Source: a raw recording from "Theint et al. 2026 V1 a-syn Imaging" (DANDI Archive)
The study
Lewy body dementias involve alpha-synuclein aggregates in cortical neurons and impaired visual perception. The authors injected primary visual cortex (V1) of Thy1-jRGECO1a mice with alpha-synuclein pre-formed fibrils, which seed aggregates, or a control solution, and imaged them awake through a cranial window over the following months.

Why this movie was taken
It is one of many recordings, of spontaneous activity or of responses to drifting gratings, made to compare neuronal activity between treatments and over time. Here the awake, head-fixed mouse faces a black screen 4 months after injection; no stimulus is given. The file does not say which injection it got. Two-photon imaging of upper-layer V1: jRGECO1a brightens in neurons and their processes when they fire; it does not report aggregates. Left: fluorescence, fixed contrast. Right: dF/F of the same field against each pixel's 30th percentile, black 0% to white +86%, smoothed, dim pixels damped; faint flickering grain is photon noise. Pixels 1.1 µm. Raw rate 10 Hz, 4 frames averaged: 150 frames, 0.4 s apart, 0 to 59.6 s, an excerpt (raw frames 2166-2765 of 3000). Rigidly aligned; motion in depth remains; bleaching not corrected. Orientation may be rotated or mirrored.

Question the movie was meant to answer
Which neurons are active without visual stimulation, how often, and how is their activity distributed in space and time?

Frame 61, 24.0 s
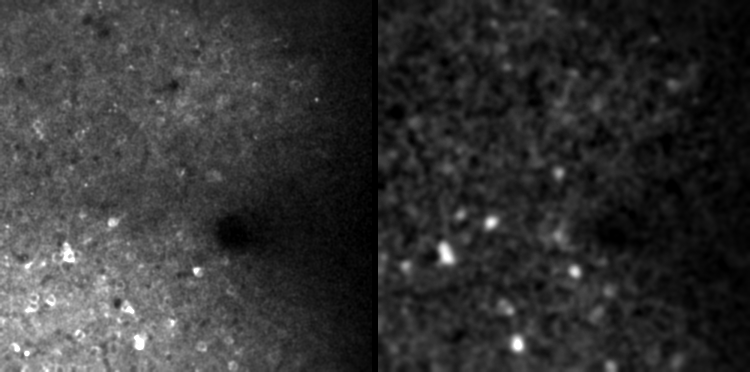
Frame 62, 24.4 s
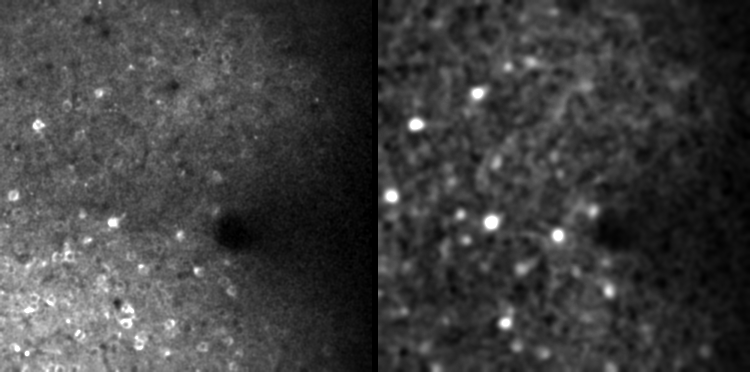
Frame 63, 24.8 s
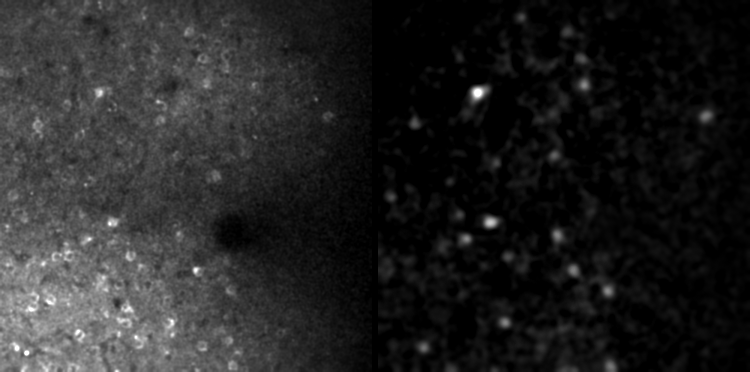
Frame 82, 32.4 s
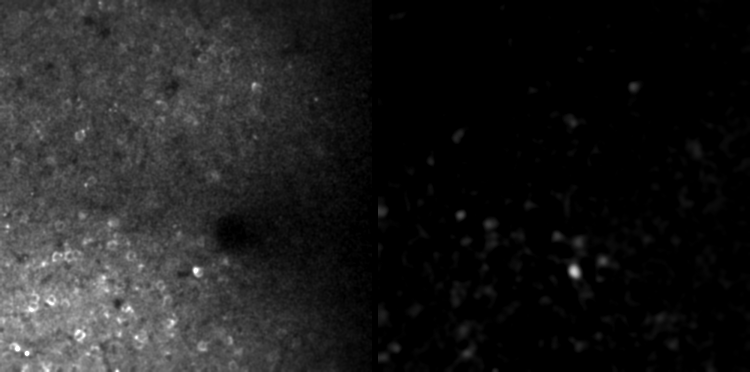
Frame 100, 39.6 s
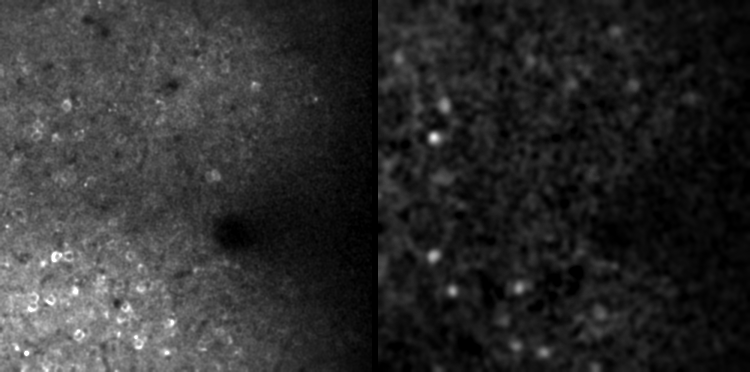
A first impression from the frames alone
The same soma and small satellite signal recur together, once joined by a thread. Frames: the margin soma and a smaller spot at a constant offset are both raised at 24.0, 24.4, 24.8, 32.4 and 43.6 s, with a thin bridge at 43.6 s. The spot is bright without the soma at 32.0 s and appears again at 46.8 s. The notes treated the thread as unsupported because it vanished, but the spot's fixed position suggests a real structure. Inference: a second neuron that often shares input with the margin soma, or a dendritic or axonal compartment that can be active on its own. Depth is a serious rival, because several of these frames coincide with plane changes; the spot alone at 32.0 s argues against depth as the whole cause.

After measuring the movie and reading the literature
Two neighbouring neurons sometimes flash together, no thread
Two spots about 35 micrometres apart in a resting mouse's visual cortex brightened together in 3 of 7 clear events of each and otherwise separately, most likely as two different neurons, and the thread seen between them in one frame cannot be told from image noise.

What could not be done comes first: there is no z-stack and the source preprint would not open, so cell identity is inferred.

A neuron at the edge of the bright cluster (A) and a smaller spot 35 µm away (B) are real structures at fixed positions. They were active together in 3 of 7 clear events of each, at 7.6, 24.4 and 43.6 s, with weaker overlap around 32 s. The reader's five joint frames are three episodes, and the distance was nearer 35 than 20 µm.

The other events are separate. B rises by about a third at 18 and 55.6 s with A below one noise unit; A rises by 78% at 0 s and 48% at 14.4 s with B at baseline. Two halves of A correlate 0.93 and of B 0.80, against 0.42 between A and B; halves share optics and smoothing, so that comparison is generous. B-alone events are the better evidence for two cells: in layer 5, soma events often fade before the tuft but tuft events are almost always seen at the soma (PMC6974354). The A-alone events are weaker evidence, because they fall where the first image-shape component is low, while 11 of 13 frames with B raised fall above its median. If that component is depth, B may partly leave focus; its resting contrast does drop slightly, from 1.109 to 1.072. Depth is not the whole cause, since events at 18 and 43.6 s lie below the median.

The thread is one frame. Its straight-line score beats 98.3% of random lines, but curved paths do as well in 8-12% of random places, nine other frames score higher, and the mean of six other joint frames has none. A line of 0.2 dF/F would be found in 93% of frames, one of 0.1 in 13%. Each frame is already a four-frame average, and smoothing in the dF/F panel can link noise grains, so the processing could have produced the thread; it could not produce two separate spots repeatedly. The 60 s excerpt limits the event counts.

The correlation is in the top 1% for its distance, but drops to 0.24 without one population event; this still exceeds shifted data (p 0.008), while onset coincidence is marginal or absent. Several other sites correlate with A or B as well or better.

So the reader's first option, a second neuron, is the better one; shared input is untested. Spontaneous co-activity of separate neurons in awake mouse visual cortex is known (PMC8376248), and this pair adds one example. Nothing here bears on alpha-synuclein.

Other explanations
1. B is a compartment of A (about 6%). For: 3 joint events of 7; one-frame thread. Against: B rises with A flat at 18 s and 55.6 s, A rises 0.78 and 0.48 with B at 0.01, compact blob, no path of 0.2 dF/F. A process dimmer than about 0.15, or leaving the plane, would be missed. 
2. B is a process or out-of-focus part of some other cell (about 12%). For: no ring. Not separable here. 
3. Depth motion makes the whole pattern (about 7%). For: B correlates 0.44 with the first image-shape component; the pair correlation is 0.52 in its upper half and 0.29 in its lower; B's resting core contrast is 1.109 at high and 1.072 at low values (A: 1.418 and 1.404). Against: B stays visible at low values; joint activity at 43.6 s and B alone at 18 s occur below its median; r stays 0.34 after regression. Whether the component is depth or activity was not tested. As a partial influence on B's visibility, depth is likely. 
4. Thread = noise in the smoothed dF/F panel (about 85% for the thread alone). For: curved-path null, and frame 112 scores higher without A or B events. Against: straight line beats 98.3% of random lines, chosen after the fact.

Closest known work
Nearest: PMC8376248 (passages opened): ensembles of co-active layer 2/3 neurons in spontaneous and evoked activity of awake mouse visual cortex. Same: spontaneous co-activity of separate cells. Differs: GCaMP6, tracked over weeks, whole ensembles. Left as new: nothing beyond one more example. 
PMC8643497 (passages opened): fibril-seeded mice, awake two-photon imaging, pairwise correlations against circular shifts; no group difference at rest, higher during whisking. Differs: somatosensory cortex, striatal seeding, 9 months; our mouse's treatment is unknown. 
PMC6974354 (passages opened): layer 5 V1 neurons; almost all tuft events also seen in the soma, about 40% of soma events fade before the tuft. So B-alone events argue against one cell, but A-alone events do not by themselves. Differs: layer 5 apical tuft. 
PMC4725109 (abstract only): pairwise correlations in anesthetized cat V1; two of five key factors are distance-related.

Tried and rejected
The straight-line thread test was suggestive (98.3%) but did not hold with curved paths, other frames or joint-frame averages. The correlation looked exceptional (top 0.7%) but falls to 0.24 without one population event, and event-onset coincidence depends on threshold (p 0.057, 0.59). Lag: 0.49 at zero, 0.43 with B one frame (0.4 s) earlier; no direction claimed. Same cells at 3 months: not found. A-alone events as clean proof of two cells: weakened by the image-shape component.

